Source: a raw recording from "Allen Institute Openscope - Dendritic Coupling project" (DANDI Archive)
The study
Awake head-fixed mice, free to run on a wheel, watch a screen while a two-photon mesoscope records two depths of visual cortex at once. The project asks whether coupling between apical dendrites and cell bodies depends on how well visual input matches predictions.

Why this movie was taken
It is one of many sessions, not chosen for what it shows, so it may be uneventful. Male mouse 634402 (Cux2-CreERT2;Camk2a-tTA;Ai93, 142 days old), anteromedial visual area; GCaMP6f in layer 2/3 pyramidal neurons brightens as calcium rises with activity. Left: nominal 46 µm, aimed at apical dendrites (may include upper somata). Right: nominal 180 µm, aimed at cell bodies. Bright cells can ghost at the same spot in the other panel. Clip 0 to 50.17 s, 160 frames, each averaging 3 raw frames (9.5 Hz), so fast events are blurred; motion-corrected, denoised, fixed contrast per panel; scale not recorded. Movies, with blank screen between: 'worms' forward 0.8-9.8 s; 'flower' reversed then forward 10.8-19.8 s; 'worms' forward then reversed 20.8-29.8 s; 'Touch of Evil' forward then reversed 30.8-39.8 s; 'flower' reversed 40.8-49.8 s. Mean running speed is 0-1 cm/s except 4 cm/s at 12.5-15 s.

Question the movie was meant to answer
How does activity in each plane behave during forward and reversed movies, and how are the two planes related?

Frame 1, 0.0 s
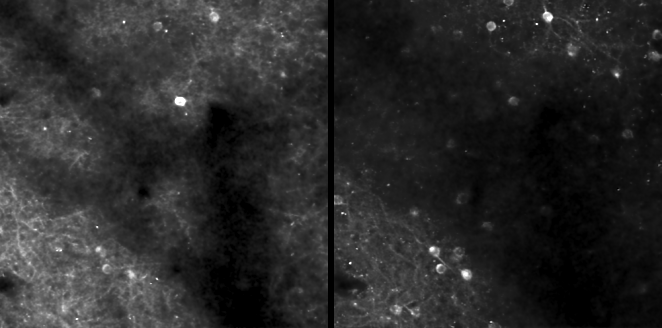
Layer 2/3 pyramidal neurons in the anteromedial visual area are being sampled at two levels. Each cell body collects input from basal dendrites and from an apical tree that branches toward the pia. In cortex generally, local and feedforward input arrives largely on basal and proximal dendrites, while much long-range feedback reaches the apical tuft. Spikes and dendritic events admit calcium, which GCaMP6f reports over hundreds of milliseconds. Forward and reversed movies hold image content similar while altering temporal order, so they can test whether predictability changes the coupling between compartments.

The screen is still blank and the mouse is nearly stationary, so this is a pre-movie state, though one frame cannot separate activity from expression level. The shallow plane is mostly fine dendritic and axonal mesh, and the deep plane holds scattered somata, several ringed because GCaMP is largely excluded from the nucleus. The intensely bright, filled shallow soma may be active, or a strong expressor with indicator in its nucleus; its faint deep counterpart is probably a ghost. Most other shallow "somata" coincide with brighter deep cells, so they are probably ghosts too, and their synchrony would not demonstrate coupling. Dark bands shared by both planes are probably shadows of overlying blood vessels, leaving neurons there poorly sampled.

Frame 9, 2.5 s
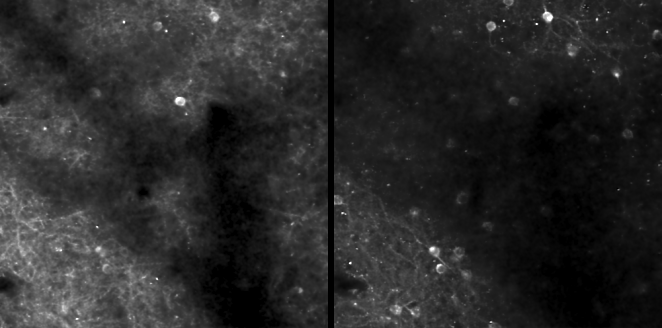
Calcium is falling in a few neurons that were already active before the movie began, while most of the population stays near its starting level. In the lower deep cluster, the soma at the edge facing the broad vessel shadow dims by 0.3 s and is close to its neighbours' baseline by 0.9-1.3 s. Because the drop starts before the 0.8 s movie onset, it is probably the tail of spontaneous spiking, as calcium is pumped out and unbinds from GCaMP6f. Its shallow counterpart vanishes with it, supporting the ghost reading. A deep soma at the far edge holds its signal until about 0.9 s and reaches baseline by about 2.2 s.

The strongly bright shallow soma also declines, and by 2.5 s it shows a dimmer nucleus inside a bright rim. It was therefore active, and its filled look was display saturation: its fainter deep ghost, which is not saturated, falls as well.

One shallow soma near the lower edge of the vessel shadow brightens to a peak at 2.2 s, with no clear deep partner, so it is probably a true upper neuron. It may be responding to forward 'worms', but one event cannot show that. The dendritic mesh shows no matching surge.

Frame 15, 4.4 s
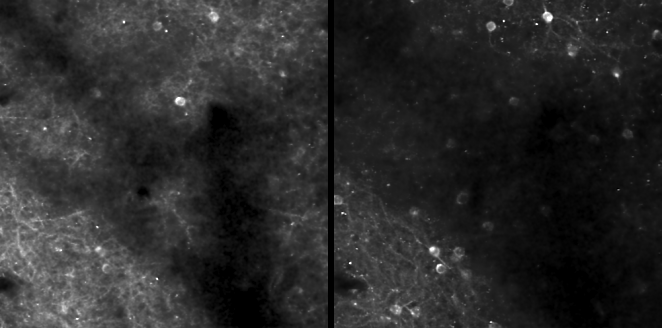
Calcium is now falling in a few shallow neurons, and no new population response appears while forward 'worms' continues. Two dim upper somata, one within the oblique vessel shadow and one beside the broad shadow, are visible at 2.5 s. They fade gradually, and by about 3.8-4.4 s they have nearly merged with the neuropil. These include the cell that brightened earlier. Its rise and roughly one-second fall fit a brief burst of spikes followed by calcium clearance, not sustained firing to the movie. Neither cell has a clear deep partner, so both are probably true upper neurons.

The brightest shallow soma dims a little further, and its faint deep counterpart weakens too, as expected of a ghost.

The dendritic mesh keeps the same pattern and brightness throughout, so no widespread tuft event is evident. Small local or fast dendritic signals could still be lost in the averaging, and resting indicator alone could keep the branches visible.

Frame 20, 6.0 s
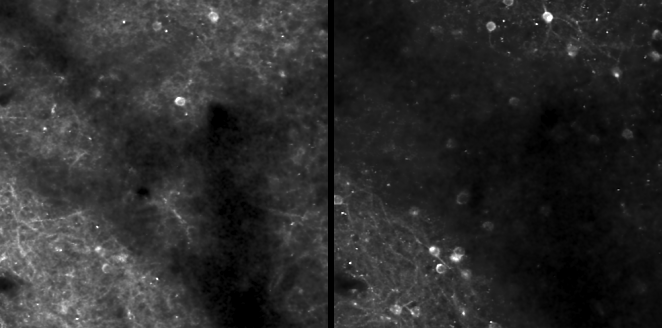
Individual neurons now fire in sequence rather than together while forward 'worms' continues. A deep soma at the upper margin peaks at 4.7 s. The deep cluster's soma facing the broad vessel shadow, the one that was fading as the clip began, follows at 5.0 s and has largely cleared by 6.0 s, which fits a short spike burst. The far-edge deep soma peaks at 5.4-5.7 s and is already falling at 6.0 s. Last, a previously inconspicuous neuron touching a ringed soma in the cluster brightens at 5.7-6.0 s, together with a small spot lower in the cluster. Staggered timing in a stationary mouse could reflect cells tuned to different movie moments, or spontaneous firing; a repeat would be needed to tell.

Faint spots at matching shallow sites accompany the deep events, so they are probably ghosts, not apical activation.

In the shallow plane, a short curved segment, a beaded process near the small round vessel and several small patches between them brighten together, peaking at 6.0 s. None has a clear deep match, so these are probably genuine calcium signals in fine neurites. Sharing one time, they could be branches of one cell or several co-active ones. Their parent somata are unknown, so coupling cannot be judged.

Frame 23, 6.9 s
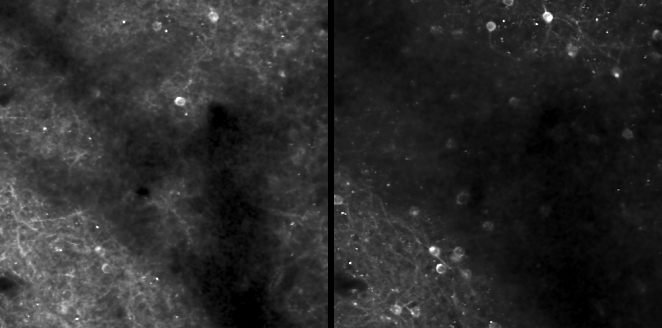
The activity that began near 5.7 s is ending, although forward 'worms' is still playing. In the deep cluster, the neuron touching the ringed soma loses most of its signal by 6.3 s and is near baseline by 6.6 s, and the small spot below it fades in step. So fast a fall suggests few spikes, with GCaMP6f signal then decaying as calcium is cleared. The neuron's shallow counterpart disappears with it, again as expected of a ghost. The far-edge deep soma is also nearly back to rest by 6.3-6.9 s.

The shallow neurite signals decay just as quickly. The short curved segment dims sharply by 6.3 s and is almost gone by 6.6 s; the extra signal along the beaded process beside the small vessel has gone by 6.3 s, leaving only its standing outline. The surrounding mesh stays steady, so tissue shifting in depth is an unlikely cause, and a brief calcium transient shared by selected neurites remains the better explanation. They overlapped in time with the deep neuron, but nothing traces them to it, so this is not evidence of soma–dendrite coupling.

The strongest somata in both planes change little, and no new population response appears.

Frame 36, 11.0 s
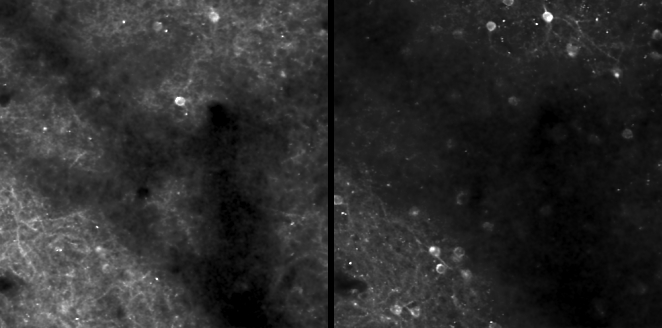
Two deep neurons fire again in turn as forward 'worms' ends, with no sign of a population response. The soma at the deep cluster's edge facing the broad vessel shadow flares at 9.2 s and has lost most of its signal by 9.8 s, about four seconds after its burst at 5.0 s. The far-edge deep soma rises at 9.5 s, stays up through 10.4 s and is falling by 11.0 s. Both began before the movie's end at 9.8 s, so neither is an offset response, and repeated bursts in a still animal suggest that these cells fire spontaneously or at several movie moments.

Other deep somata in the cluster, including the crescent-shaped ringed one, dim slightly and together, as do the ringed cell's shallow ghost and some thin fibres. The beaded shallow process keeps its outline and weakens a little by 11.0 s, while the small vessel's dark core fills in. Such shared, small changes fit a slight shift in depth better than several cells tapering off at once.

Reversed 'flower' has run only about 0.2 s by 11.0 s, too briefly to judge with GCaMP6f.

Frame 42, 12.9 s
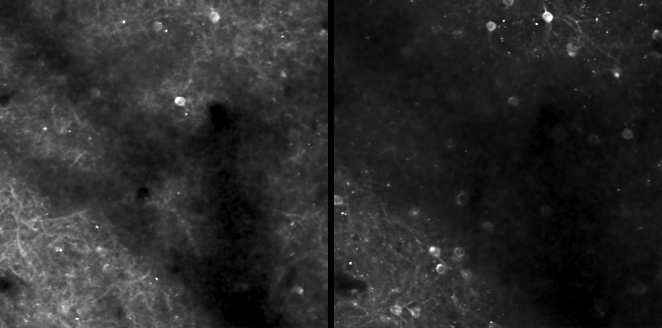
One upper-layer neuron becomes active early in reversed 'flower'. Its soma, in the shallow plane on the far side of the broad vessel shadow, is barely visible at 11.0 s, stands out by 11.7 s, holds a plateau and is climbing further at 12.9 s. It has no clear deep partner, so it is probably a true shallow cell rather than a ghost. Lasting more than a second, the signal suggests repeated spikes, not one brief burst. The onset falls within about a second of the movie starting, which could be a visual response, but spontaneous firing would look the same without repeats.

The brightest shallow soma fluctuates only slightly and still shows a dimmer nucleus at 12.9 s. Its unsaturated deep ghost has crept up since about 10.5 s, so its calcium has probably risen a little, starting before this movie.

Running is recorded only as a mean for 12.5-15 s, so its exact start is unknown. The upper cell's first rise at 11.7 s came before that period and cannot be explained by it; the renewed climb at 12.9 s could be. Through 12.9 s neither the dendritic mesh nor the deep somata show a shared rise, though GCaMP6f may need longer to reveal a locomotion effect.

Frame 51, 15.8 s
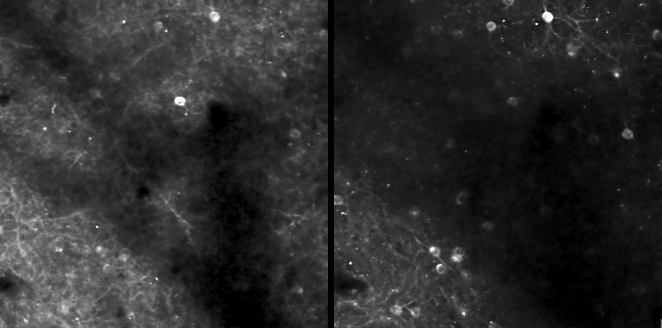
The running period (12.5-15 s) brings a cluster of rises in individual layer 2/3 neurons and neurites rather than a field-wide surge. The true shallow cell beyond the broad vessel shadow reaches its peak at 13.3 s and then declines by 14.8 s. The brightest shallow soma jumps at 13.3-13.6 s and looks filled again. The deep cluster's edge soma flares at 13.3-13.6 s and is at baseline by 14.8 s. A short neurite in the lower shallow patch and a thin process beside the curved segment flash at 13.6 s. The upper deep soma rises at 13.9-14.2 s and stays raised.

So many onsets within about a second fit arousal or locomotor input reaching selected cells; most others do not change. In other work, anteromedial neurons include ones positively and ones negatively correlated with running (PMC8967903). One run cannot separate locomotion from reversed 'flower'.

After the run, an isolated deep soma beyond the shadow climbs from 14.5 s. By 15.8 s the neuron touching the ringed soma, active near 6 s, flares again with the small spot below it, and the beaded process and curved segment start to brighten. Faint shallow copies of these somata are probably ghosts.

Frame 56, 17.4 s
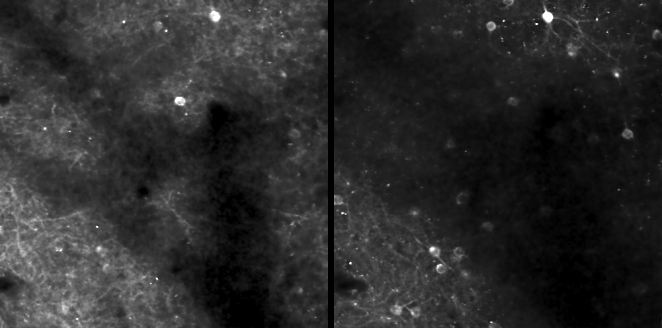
Two separate calcium events follow the end of running, early in what should be forward 'flower' if the movie switches midway. First, scattered shallow neurites peak together at 16.1-16.4 s: the beaded process, the curved segment, a straight oblique process, an arc near the bright soma and several small patches. They then decay together, mostly back to baseline by 17.0-17.4 s, while the surrounding mesh stays steady. They repeat the set seen near 6 s more strongly, which suggests branches of one neuron, perhaps an apical tuft, or several co-active cells. The deep neuron touching the ringed soma and the small spot below it fire in the same episode, but peak about 0.3 s earlier and clear by 16.7 s.

Second, the upper deep soma, already raised since 14.2 s, surges with its dendrites at 16.4 s. Spikes invading the dendrites probably link these compartments, and the soma is still bright at 17.4 s. The matching shallow flare repeats its soma and proximal branch, so it is probably a ghost. The surge trails the neurites by no more than a frame or two, too little to settle whether they are related.

The isolated deep soma beyond the shadow peaks at 16.1 s and is already declining.

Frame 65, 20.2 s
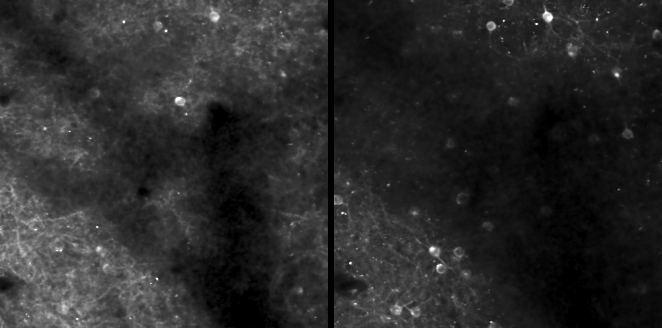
Calcium is clearing from several active neurons through the last part of the 'flower' movie, with one new burst but no population response. The upper deep soma is still strongly bright at 17.4-17.7 s, then reaches its resting level by 18.3 s, a ringed soma with faint dendrites. Soma and dendrites fading together supports a shared, spike-driven calcium signal in one cell. The shallow counterpart dims over the same period, as a ghost would.

The isolated deep soma beyond the broad vessel shadow declines steadily and has lost most of its signal by 18.9 s. Having risen slowly from 14.5 s and outlasted the run, it was probably firing repeatedly, although neither the movie nor delayed arousal can be assigned as the cause. The brightest shallow soma holds its calcium until about 18.0 s, then falls.

The new event is a ringed deep soma at the far edge, which jumps at 18.6 s and is nearly back by 19.2 s, a brief burst that no neighbour joins.

The beaded shallow process weakens slightly by 20.2 s, while the surrounding mesh stays largely steady. No shared response marks the movie's end at 19.8 s, though 0.4 s is short for GCaMP6f.

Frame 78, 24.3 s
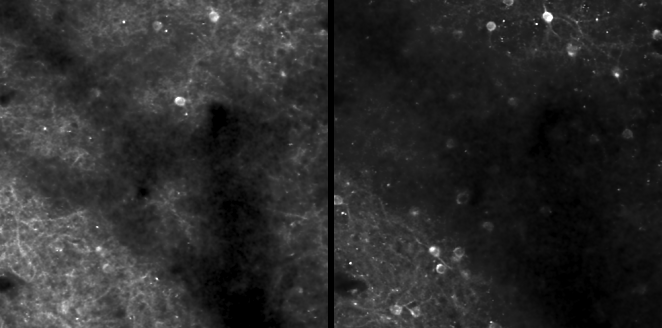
One shallow neuron shows a modest, brief rise after forward 'worms' returns at 20.8 s, while the wider population stays quiet. The soma on the far side of the broad vessel shadow is already slightly raised before the movie starts, peaks at 22.4-22.7 s and is falling by 23.0 s and weak by 24.3 s. This is probably the cell that rose soon after reversed 'flower' began, and the one active early in the first 'worms'. Rises about one to two seconds after onset in different movies would hint at sensitivity to movie onset rather than to content or direction, but the present rise is small, starts from a drifting baseline, and chance firing remains possible. No matching deep soma brightens.

The isolated deep soma beyond the shadow finishes losing calcium and is at rest by about 22 s. The soma at the deep cluster's edge gives only a small bump at 22.7 s. The strongest somata in both planes stay bright, and the shallow mesh keeps its pattern.

By 24.3 s the upper deep soma and a short shallow neurite beyond the broad shadow have begun to brighten.

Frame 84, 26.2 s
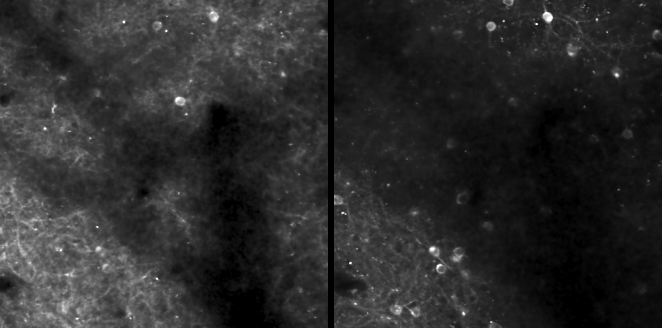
A possible recurring ensemble becomes active about half a second after the probable switch to reversed 'worms' (about 25.3 s, if midway). By 25.9 s, the deep neuron touching the ringed soma flares with the small spot lower in the cluster, while the curved shallow segment appears. The curved segment peaks at 26.2 s, as the deep flare fades, and part of the beaded process and the straight oblique process brighten with it.

Similar deep and shallow sites were active together near 5.7-6.0 s and 15.8-16.1 s, each about 5 s after movie onset. Three coincidences across different movies make chance less likely and suggest timing or a mid-movie transition matters more than direction. They strengthen the case for linked activity, but not for one cell: the curved segment lies more than ten soma diameters away laterally, a long reach for one layer 2/3 tuft, so axons or co-active neurons are plausible.

Separately, the upper deep soma surges at 24.6-24.9 s, before that switch, then declines with its shallow ghost. A short shallow neurite beyond the broad shadow flashes at the same moment, but it stayed dark when that soma surged at 16.4 s, so the match is not evidence of coupling.

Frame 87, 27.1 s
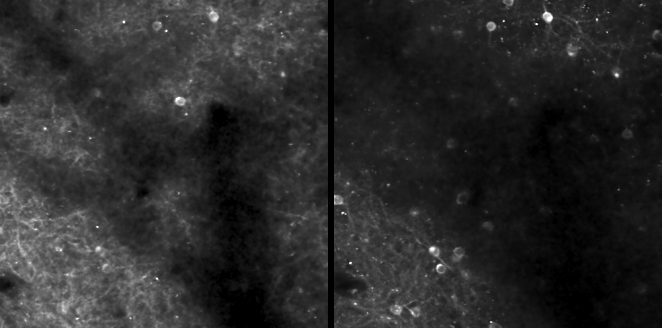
The possible ensemble is shutting down about a second after it appeared, still during what should be reversed 'worms'. The deep neuron touching the ringed soma fades back toward a faint outline by 26.8-27.1 s, and the small spot lower in the cluster disappears along with it. The curved shallow segment weakens at 26.5 s and by 26.8 s is only a thin, dim beaded thread. The neurite stays in focus while its signal falls, so calcium clearance explains the loss better than a depth shift. The beaded process beside the small vessel softens as well.

One short neurite in the lower shallow patch instead peaks at 26.5 s, as the curved segment is already falling, and is nearly gone by 26.8 s. This lag suggests independent or sequentially active processes rather than one event sweeping a single tuft. It has no clear deep match, so it is probably not a ghost.

The upper deep cell's dendrites also dim, while the surrounding mesh and strongest somata hold steady.

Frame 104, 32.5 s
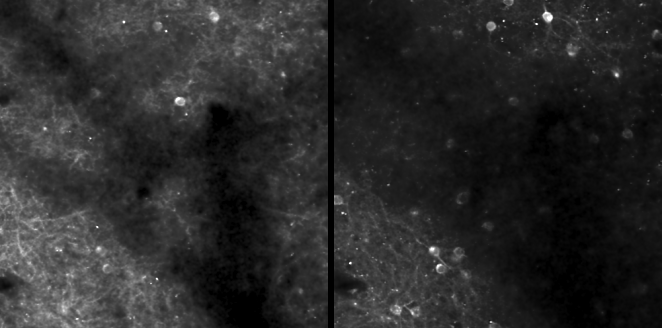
One neuron in the lower deep cluster fires two bursts around the end of what should be reversed 'worms', while the rest of the population stays quiet. Its soma, at the edge facing the broad vessel shadow, is at rest at 28.7 s, bright by 29.0 s, peaks at 29.3 s and has lost most of its signal by 30.0 s. It then rises again from 30.6 s, peaks at 30.9 s and is back to baseline by 31.9 s. Two peaks with partial clearance between them indicate separate spike bursts, not one sustained discharge. The first rose before the movie ended at 29.8 s, so it cannot be an offset response; the second began in the blank, before 'Touch of Evil' started at 30.8 s, so onset did not trigger it. A faint shallow patch at the same site brightens around 29.3-29.7 s, so it is probably a ghost.

No shared response follows the onset of 'Touch of Evil', at least through 32.5 s, in a nearly stationary mouse.

Shallow branches in the lower patch grow gradually crisper as the small vessel's dark core enlarges. Together these changes suggest slow tissue movement in depth, probably partly reversing the earlier drift, rather than rising dendritic calcium.

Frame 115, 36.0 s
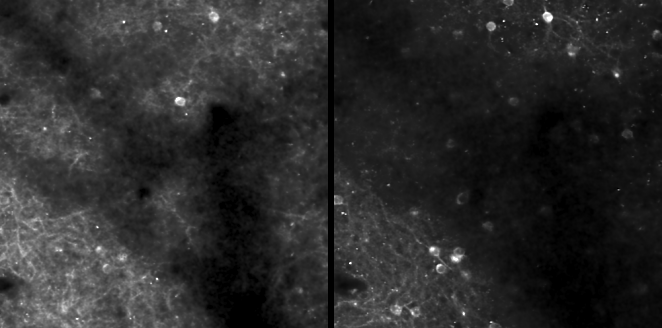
The possible ensemble reactivates, about 5.2 s into 'Touch of Evil', but mainly in its deep members. The deep neuron touching the ringed soma is still at baseline at 35.3 s and as bright by 36.0 s as in any earlier event. The small spot lower in the cluster flares with it, while the curved shallow segment reappears only as a faint thread and the other shallow patches stay near rest. A fourth event at roughly ten-second spacing, now in a third movie, favours movie timing over content. Reversal cannot be required, because the first event came during uninterrupted forward 'worms', although an internal rhythm remains possible. A full deep response with so weak a shallow one argues that the neurites do not simply report this soma's spikes. The shallow spot at the soma's own site is probably a ghost.

Earlier, the deep soma at the cluster's edge flares at 33.4 s, has lost most of its signal by 34.1 s and is near baseline by 34.7 s, fitting a short spike burst.

The shallow cell beyond the broad vessel shadow brightens modestly, peaking at 34.4 s, more than 3 s after movie onset, which weakens the suggestion that it responds to onsets.

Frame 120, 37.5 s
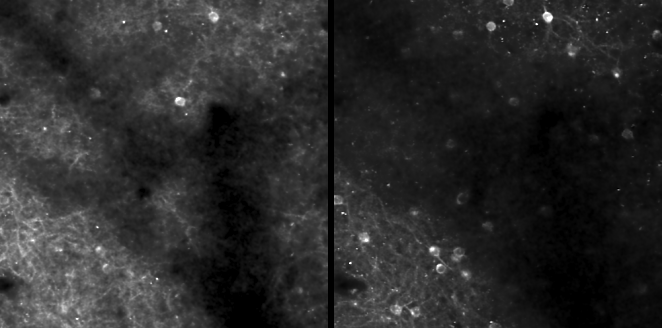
The possible ensemble shuts down again and a different layer 2/3 neuron takes over, during what should be reversed 'Touch of Evil'. The deep neuron touching the ringed soma dims sharply by 36.3 s, then keeps a weak residual signal until about 37.2 s. Such a fast first fall suggests a short spike burst followed by calcium clearance. Its shallow ghost disappears with it, and the faint curved shallow thread also fades. The small spot lower in the cluster gives only a slight second bump at 37.2 s.

A previously inconspicuous deep soma, in the same patch but well away from the cluster, starts rising at about 37.2 s and is bright by 37.5 s. It starts nearly 2 s after the probable switch to reversed playback, so it could be tuned to this part of the movie or firing spontaneously. The soma at the cluster's edge, which burst at 33.4 s, is also brightening at 37.5 s.

Part of the beaded shallow process brightens slightly toward 37.5 s, while the ensemble's deep neuron is declining. This again shows that shallow neurites and that soma can change independently, though a small depth shift could contribute.

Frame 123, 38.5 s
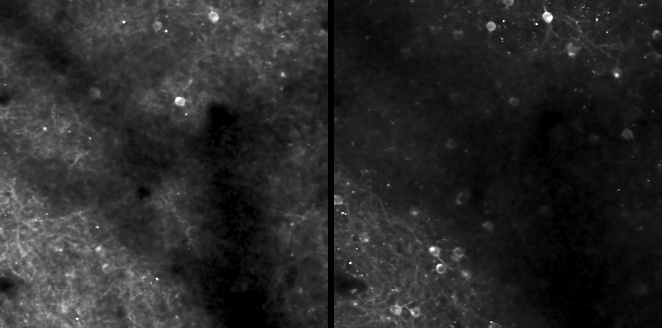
The neuron that took over in the lower deep patch, well away from the cluster, stops firing, and its calcium clears quickly. Its soma peaks at 37.5 s, is still bright at 37.9 s and has lost most of its signal by 38.2 s, leaving a weak residue at 38.5 s. With its start near 37.2 s, the main event lasts about a second, so a short spike burst fits better than sustained firing to reversed 'Touch of Evil'.

The soma at the deep cluster's edge peaks slightly later, at 37.9 s, and is near baseline by 38.2-38.5 s. The two cells therefore overlap but are not in step, while the ensemble's own deep neuron returns to its resting outline. This looks like loosely timed firing of individual cells rather than one fixed unit.

Faint shallow spots at both sites come and go with their deep partners, so they are probably ghosts. The shallow branches around them hold steady, giving no sign of an accompanying tuft event, though a weak or fast one could be missed.

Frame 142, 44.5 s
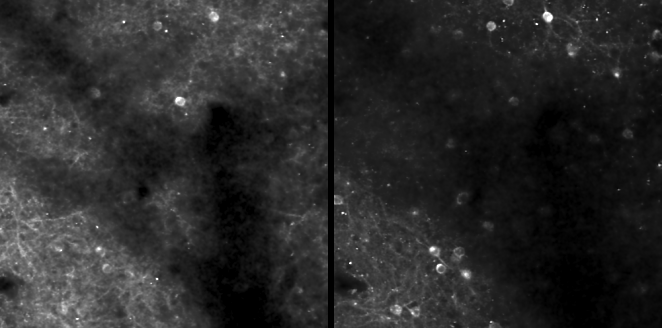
Two deep neurons fire repeated bouts while most of layer 2/3 holds steady. The far-edge deep soma rises at 38.8-39.1 s, while 'Touch of Evil' still plays, strengthens to a peak at 40.7 s around the end of the blank, and is back near rest by about 42.3 s. Its double-peaked rise over two seconds suggests repeated spiking. The soma at the cluster's edge facing the broad vessel shadow is at rest at 39.8 s, peaks at 40.1 s, is near baseline by 41.3-41.7 s and is bright again at 44.5 s. Clearing within about 1.3 s fits a brief spike burst. Its first bout begins in the blank screen; the second comes about 3.7 s into reversed 'flower'. Neither image content nor reversal therefore seems sufficient to explain it. The faint shallow spot matching the first bout is probably a ghost.

No shared response marks the movie's end at 39.8 s or the start of reversed 'flower' at 40.8 s. The isolated deep soma beyond the shadow and the straight oblique shallow process stay at rest. Thicker dendrites in the lower shallow patch stay nearly constant, so these bouts show no accompanying widespread dendritic event.

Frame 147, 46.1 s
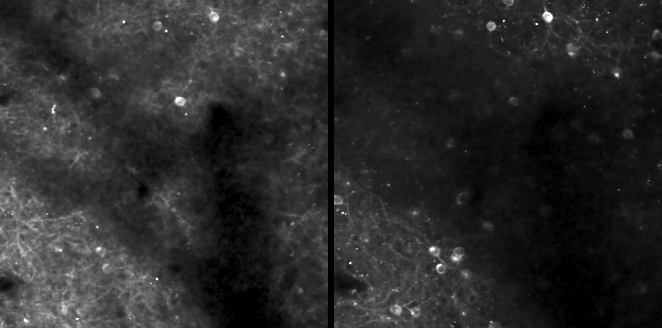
The possible ensemble fires for a fifth time, about 5 s into reversed 'flower', just after other deep neurons have finished their bursts. The curved shallow segment brightens by 45.8 s and strengthens by 46.1 s, joined weakly by the beaded process beside the small vessel. The deep neuron touching the ringed soma rises over the same interval, the small spot below it more faintly, and several small shallow patches also appear by 46.1 s, much as at 16.1 s, although the straight oblique process barely takes part. The surrounding mesh stays steady, so calcium entry into selected neurites is likelier than a depth shift.

This movie plays in one direction, so a mid-movie reversal is again unnecessary. The recurrence near every ten seconds fits timing relative to movie onset, but the movies are spaced at the same interval, so an internal rhythm cannot be excluded. The scattered neurites could belong to a shared axon, one tuft or several co-active cells, and nothing traces them to the deep soma.

The soma at the cluster's edge falls by half at 44.8 s, flickers up at 45.1 s, then clears by 45.8 s. The far-edge deep soma is bright at 44.8-45.4 s and fading by 46.1 s.

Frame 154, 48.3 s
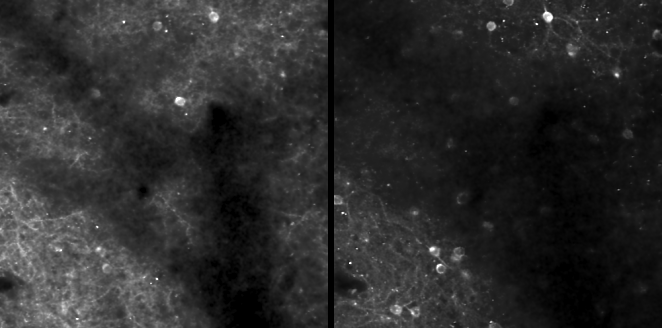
The deep neuron touching the ringed soma fires a second burst while the shallow neurites stay near rest, and reversed 'flower' is still playing. After its flare at 46.1 s it is nearly back to rest by 46.7 s, rises again from 47.0 s to almost the same brightness at 47.3 s, and then declines to a dim outline by 48.3 s. The curved shallow segment loses most of its signal between 46.1 and 46.7 s and barely stirs at 47.3 s. The small scattered patches fade over the same half-second and do not return, and only the beaded process brightens slightly.

The segment persists as a faint thread through 48.3 s, so it is still in focus and calcium clearance explains its loss better than movement out of the plane. Two similar bursts of one soma, only the first joined by the scattered neurites, argue that most of these neurites are not simply driven by that soma's spikes. They probably belong to other cells, or are branches that its spikes do not always invade.

An arc below the brightest shallow soma becomes clearer, where slight depth drift is likelier than new activity. The mesh and strongest somata hold steady, and no population response appears.

